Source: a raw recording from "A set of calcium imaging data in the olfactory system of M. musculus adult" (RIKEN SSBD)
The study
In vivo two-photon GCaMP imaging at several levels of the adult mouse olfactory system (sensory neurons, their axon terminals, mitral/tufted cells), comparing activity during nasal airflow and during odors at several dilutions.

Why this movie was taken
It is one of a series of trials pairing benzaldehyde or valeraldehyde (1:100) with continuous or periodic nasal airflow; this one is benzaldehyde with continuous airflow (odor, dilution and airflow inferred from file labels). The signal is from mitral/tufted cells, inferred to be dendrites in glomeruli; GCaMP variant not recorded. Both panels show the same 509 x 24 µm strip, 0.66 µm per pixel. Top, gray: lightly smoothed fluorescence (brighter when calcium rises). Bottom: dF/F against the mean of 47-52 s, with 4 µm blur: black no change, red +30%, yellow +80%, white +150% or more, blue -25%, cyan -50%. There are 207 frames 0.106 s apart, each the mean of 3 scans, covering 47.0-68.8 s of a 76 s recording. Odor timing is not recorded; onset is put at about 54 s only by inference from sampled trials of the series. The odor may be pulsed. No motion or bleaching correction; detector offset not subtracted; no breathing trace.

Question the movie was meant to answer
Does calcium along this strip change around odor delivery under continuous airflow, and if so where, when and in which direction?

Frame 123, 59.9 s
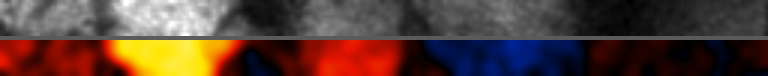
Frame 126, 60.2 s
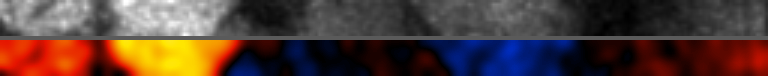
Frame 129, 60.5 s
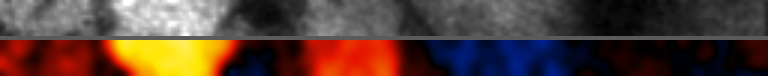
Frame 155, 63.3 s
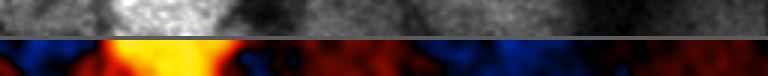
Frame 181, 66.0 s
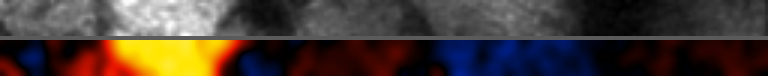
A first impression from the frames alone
When the first glomerulus stops pulsing, the second and third stop dipping, as if each cycle had been interrupting a tonic drive. Seen: while the rhythm runs, third-territory calcium returns to baseline and the second drops to its troughs near the time the first peaks (59.1, 59.7, 60.2 s). When the first misses its next peak near 60.9 s, the third does not return to baseline. It makes its largest peak (nearly 40% at 60.7 s), then settles near 15-20% for about 2 s, well above its earlier troughs. The second loses its troughs and stays near 80%. Inference: the rhythm in these two may be sustained excitation cut short each cycle, by inhibition linked to the first or unseen glomeruli or by a periodic drop in input, rather than a train of separate excitations. That would make the apparent firing order partly a pattern of rhythmic termination. Alternative: the odor or air state after the last pulse simply supplies constant input to the second and third.

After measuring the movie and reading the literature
Two glomeruli stop dipping when odor pulsing ends
When the odor-period pulses stop at about 60.5 s, two patches of mouse olfactory-bulb output dendrites lose their rhythmic dips, but they settle close to their earlier average level, so the movie does not show that a neighbouring glomerulus had been interrupting them.

The tests that would settle the cause could not be run: there is no valve or breathing record, no glutamate imaging and no block of inhibition. What follows concerns timing and level only.

The reader saw something real. Mitral/tufted dendrites here pulse at 1.67 Hz from about 54.6 to 60.5 s, and the third territory's troughs fall 0.03 s before the first's peaks. After the first's last peak at 60.29 s, the second and third lose their troughs. The third averages 18% over 61-63 s, against troughs near -1%; the second holds 77.5%. Both losses repeat in the one matched trial (2 of 2). The unusually tall last peak does not (1 of 2).

The proposed meaning is not supported. If a tonic drive had been interrupted, removing the interruptions should raise the mean level. The second territory's mean changes by 1.1 and 0.5 points, well inside its own variation. The third's rises by 3.9 and 5.0 points, hardly beyond the largest steps found elsewhere in the same traces (4.6 and 4.7), and it is back at its cycle mean within about 1 to 2.5 s. Loss of modulation when the pulsed stimulus ends, the reader's own alternative, is enough for these two trials.

The first glomerulus is a poor candidate for the cause. The third departs from its cycle one or two frames before the first does in both trials, though calcium lag weakens this. Under periodic airflow the first's peaks halve during odor while the third's troughs stay flat (2 of 2). The third also rises at offset under valeraldehyde, when the first is silent (2 of 2), although another glomerulus could act there. Against my reading, trough depth and the first's peak correlate with the sign expected of inhibition in all four benzaldehyde trials (rho -0.24 to -0.50), none significant with eight cycles.

A separate, clearer result appears in the other conditions. The third has an odor-off rise of 10-23 points in 4 of 6 trials, beyond each trace's null. It is clearly suppressed during odor in 3 of 6 and weakly in 1. In the two trials at issue it is not suppressed on average. Odor-off and inhibited responses are known in mouse glomerular regions and juxtaglomerular cells. Published work leaves both reduced glutamate input and postsynaptic circuits open as causes.

Blur and averaging do not create the loss of dips, and background does not rise, but 0.106-s frames limit event order. This is one field and two trials per condition, and odor offset is inferred. The likely source paper could not be opened. What remains is an ordinary end-of-stimulus change, with an off-response in one glomerulus as a known kind of event.

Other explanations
1. Tonic drive to B and C cut short by inhibition linked to A: about 7%.
For: trough times match A's peaks within 0.06 s.
Against: (a) C leaves its cyclic course before A does in 2 of 2 Bz/continuous trials, but by only one or two frames (60.55 against 60.76 s; 60.55 against 60.65 s). The order C-before-A held in 16 of 18 settings of harmonics and window at |z|>4. In the other two counts: with one harmonic C is at 60.65 and A at 60.76 s, still in order; with |z|>6 and one harmonic the replicate's C is not detected until 65.2 s, so that setting fails. Calcium lag makes this order supporting, not decisive.
(b) A's peaks halve in 2 of 2 Bz/periodic trials (55 to 24; 59 to 28) while C's troughs stay flat (-12 to -17; -10 to -13). Over 8 cycles A peak against C trough gives rho -0.24 to -0.50, p 0.21-0.57 in 4 of 4 trials. The sign is that expected of inhibition, but it is not significant.
(c) A is silent in 2 of 2 Val trials and C still rises; another glomerulus could act there, so this does not exclude A under benzaldehyde.
(d) B shows no net rise.
2. Cyclic interruption by unseen glomeruli or granule-cell inhibition: about 20%. For: clear below-baseline C in 3 of 6 trials. Against: no below-baseline C in the 2 trials at issue; not separable from input.
3. Odor-off response of C (release, rebound or input) as the main cause of the main movie's plateau: about 30%, overlapping the best explanation. For: 4 of 6 trials elsewhere. Against: marginal in the 2 trials at issue.
4. Imaging artefact: under 3% (drift at most 0.5 display px; no repeated frames, all sub-ROIs agree).

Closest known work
Nearest: PMC3578271 (passages opened). OFF and inhibited responses imaged in mouse juxtaglomerular cells and in glomerular regions (91 responding: 87% ON, 11% inhibited, 2% OFF), with OFF latency following stimulus duration. Same: a calcium rise at odor offset. Differs: the passages read do not describe a glomerulus with both pulses and an off-rise, nor M/T dendrites. Left as new: one such glomerulus, in 4 of 6 trials of one field.
PMC8059884 (passages opened): M/T calcium suppression nearly always accompanied by glutamate suppression; tonic and inhalation-linked glutamate signals. Supports an input account; does not test the end of a rhythm.
PMC8578712 (passages opened): M/T suppression persists under GABA-B block and is lost with APV+NBQX; supports a circuit contribution.
PMC6597857 (passages opened): inhalation-linked phasic suppression in M/T cells, also with clean air; slow single inhalations.
PMC5179112 (passages opened): respiration-linked excitation followed by inhibition; optogenetics and model.
PMC3610170 (passages opened): sniff bursts can mimic offset responses; a caution here.
Iwata et al. 2017: not opened.

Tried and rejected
Motion or field mismatch; splices and sub-ROI effects; saturation; background rise. 'Largest peak when A is missed': 1 of 2 matched trials. My own first reading, that C has an off-rise in every trial: cut to 4 of 6 after a null-step test. Suppression in four trials: cut to 3 clear plus 1 weak. Interrupted drive in B: no net rise. A-graded inhibition of C: no significant cycle-by-cycle relation in 4 of 4 trials, 8 cycles each, low power. Exponential fits of C's decay were poorly constrained (tau 5-30 s) and are not used.

